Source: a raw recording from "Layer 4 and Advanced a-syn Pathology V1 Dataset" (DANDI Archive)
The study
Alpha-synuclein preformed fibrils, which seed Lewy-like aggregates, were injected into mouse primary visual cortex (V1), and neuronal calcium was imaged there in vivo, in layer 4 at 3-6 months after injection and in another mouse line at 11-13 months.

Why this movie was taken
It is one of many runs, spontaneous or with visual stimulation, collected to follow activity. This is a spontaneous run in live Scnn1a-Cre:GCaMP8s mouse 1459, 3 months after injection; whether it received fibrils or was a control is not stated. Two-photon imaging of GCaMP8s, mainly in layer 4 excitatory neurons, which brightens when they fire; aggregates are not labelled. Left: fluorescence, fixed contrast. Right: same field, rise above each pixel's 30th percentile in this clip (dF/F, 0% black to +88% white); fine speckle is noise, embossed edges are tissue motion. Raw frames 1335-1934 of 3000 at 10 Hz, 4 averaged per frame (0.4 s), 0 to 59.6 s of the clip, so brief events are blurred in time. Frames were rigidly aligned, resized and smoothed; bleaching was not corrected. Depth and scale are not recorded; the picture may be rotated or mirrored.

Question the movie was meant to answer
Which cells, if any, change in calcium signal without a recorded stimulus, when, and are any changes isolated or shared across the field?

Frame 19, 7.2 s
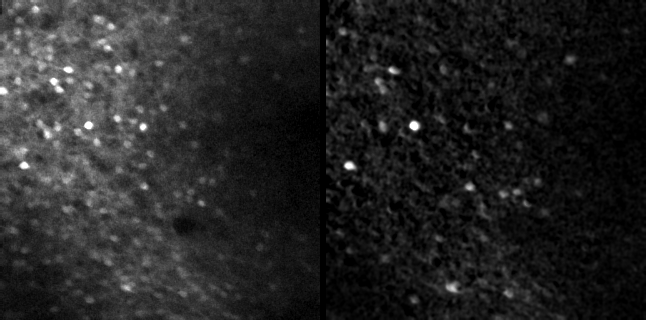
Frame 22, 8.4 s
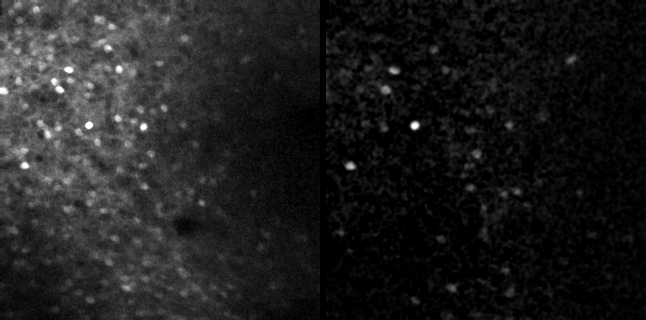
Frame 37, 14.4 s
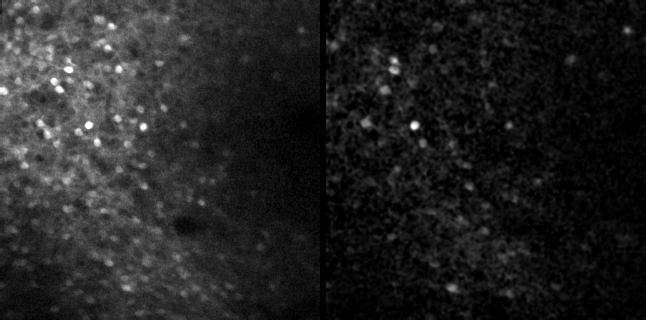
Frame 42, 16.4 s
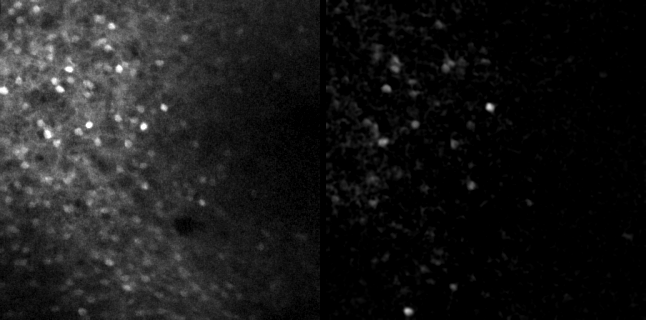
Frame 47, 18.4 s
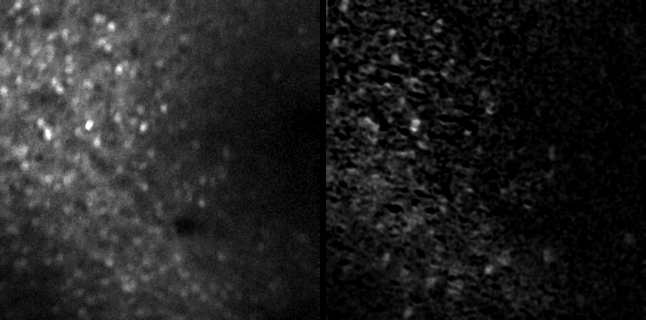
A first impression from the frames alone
The same compact group of neurons appears to co-activate repeatedly, with a different leader each time. Seen: by relative position, overlapping subsets of the same somata are raised at about 6.8-7.2, 14.4-15.2, 33-35.6, 36.8-38.4 and 49-54.4 s. The leader changes: one cell of the oblique pair at 34-35.6 s, its partner at 37.2 s, the lower member of the upper pair at 52.4-52.8 s. One oblique-pair cell also fires largely without the group, at 0 s and around 42.8-45.6 s. The notes describe these as separate local events and do not say that membership recurs. Known: recurring spontaneous ensembles are described in mouse V1. Inference: a local recurrent subnetwork with stable membership but flexible order. Caution: identity was matched by eye, and the 6.8, 36.8 and 50.8 s episodes overlap tissue motion.

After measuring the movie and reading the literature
Neighbouring visual-cortex neurons sometimes light up together
In one minute without a recorded stimulus, six neighbouring neurons in one mouse's visual cortex overlapped in activity more than chance, all six together in two episodes and at least four in the average of three of the five reported; the five cells first named never all lit up at once, and no consistent or switching leader could be shown.

The claim that five neighbours form a stable, recurring group with a changing leader fails in three ways. All five are never active together (0 of 139 usable frames). Separate episodes with four or more of the named five are not more numerous than chance (4 against 2.2, p=0.145). Leader order needs the 10 Hz frames, which were not supplied; in these 0.4 s averages 'leader' means brightest, and B, called leader at 52.4 s, is among the last to rise.

What remains is a looser co-activity. At least three of the five named cells rise in 5 of 5 reported episodes, B and D in all five, but those times were picked by eye. In a test over all usable frames, four or more of the named five overlap in 21 frames against 7.1 expected (p=0.008). Six cells (A, B, D plus F, H, I) do so more strongly: four or more in 26 frames against 6.2, and all six in 9 frames, forming two episodes at 37 and 51-53 s. Groups chosen in one part of the clip stayed more correlated than random local sets in 9 of 12 held-out comparisons. Nearby somata stayed flat, and removing background motion components did not weaken the correlation.

Identity was partly mistaken. The 'soma below' is E in two episodes and F in three, and the two are anticorrelated. C fires its largest event alone and barely correlates with A, B or D overall.

Several measurements speak against a special local circuit. A cell about 180 px away follows the six at 0.75. Small neighbourhoods of four or five cells are not unusual for their position (p=0.10, 0.21), larger ones are only moderately so. Both all-six episodes coincide with a shift in background texture, so movement or arousal may drive them. A comparable cluster occurs in 2 of 4 other movies, both from this mouse, and in 1 of 4 with smaller neighbourhoods.

Processing could matter. Averaging four frames hides order and can make successive spikes look simultaneous; the percentile baseline cuts off decreases; and the clip is 600 of 3000 frames, so recurrence over the run is unknown. Averaging does not by itself explain overlap above circular shifts of the same averaged traces. Residual focus change is not fully excluded.

Seen: overlapping calcium rises in one field of one mouse. Untested: connections, cause, behaviour, fibrils. Recurring spontaneous ensembles with partial membership are known in layer 2/3 of mouse visual cortex (PMC8376248); this adds one layer 4 example. The record reports none of it.

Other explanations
1. Shared drive (movement, arousal, eye position, stray light) to cells with similar preferences; about 50%, compatible with the best explanation. For: a background component shifts near 36-38 and 50-52 s, the two episodes in which all six join; a distant cell joins. Against a field-wide state: distant active cells are on at 0.177 during group events and 0.150 otherwise, p=0.28, and 16-19 of 81 active cells are on in every reported episode. Behaviour and eye data not supplied, so untested.
2. Tissue motion or focus as main cause: about 10%. For: sharpness drops at 18-23 s; E follows a background component, r 0.70; both all-six events coincide with a component shift. Against: regression does not weaken the correlation, nearby cells stay flat.
3. Optical cross-talk or neuropil: about 5%. Ring at most about 21%; touching A and B r 0.29. H and I touch (r 0.43), so they are not fully independent.
4. Chance and selection by eye among 81 active cells: about 20%. For: the event-count and 4-5-cell position tests above. Against: held-out tests.
5. Fibril-related synchrony: not assessable; treatment unknown.

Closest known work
Nearest: PMC8376248 (opened in passages). Awake mouse visual cortex, layer 2/3: neurons significantly co-active in spontaneous and evoked activity form ensembles; stable ones keep about 68% of neurons over weeks and replace the rest. Same: recurring spontaneous co-activity with partial membership. Differs: layer, three sessions a day over weeks, no fibril study. Left as new: only one example in a layer 4 field, over one minute.
PMC8643497 (opened in passages): fibril-seeded mice, layer 2/3 somatosensory cortex, 9 months. Pairwise correlation unchanged when stationary, raised during whisking. Same: fibril model, circular-shift comparison. Differs: area, layer, controls known, field-wide pairs.
PMC4974656 (opened, only the abstract passage returned): weak clustering of tuning in mouse V1; a possible reason for neighbours sharing drive. Differs: tuning, not spontaneous events.
PMC10774145 (not opened, abstract): optogenetic ensembles activate nearby similarly tuned cells and suppress beyond 30 um. Differs: driven, not spontaneous.

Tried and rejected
- Left-panel traces: saturated in B, C, D; right panel used.
- Motion as the cause: four background components regressed, correlation kept.
- Field-wide event: no significant rise in distant active cells.
- Leader or fixed order: brightness only; rises near-simultaneous or in a different order.
- More episodes than chance: not shown for four or more cells at 15%.
- General short-range correlation in the field: none (near pairs p=0.11).
- Same field in other runs of mouse 1459: no match.
- Not run: raw 10 Hz order and all 3000 frames (not supplied); comparison with the visual-stimulation run cell by cell (different field).
- A check failed on a typing error and gave no result; rerun as a check.

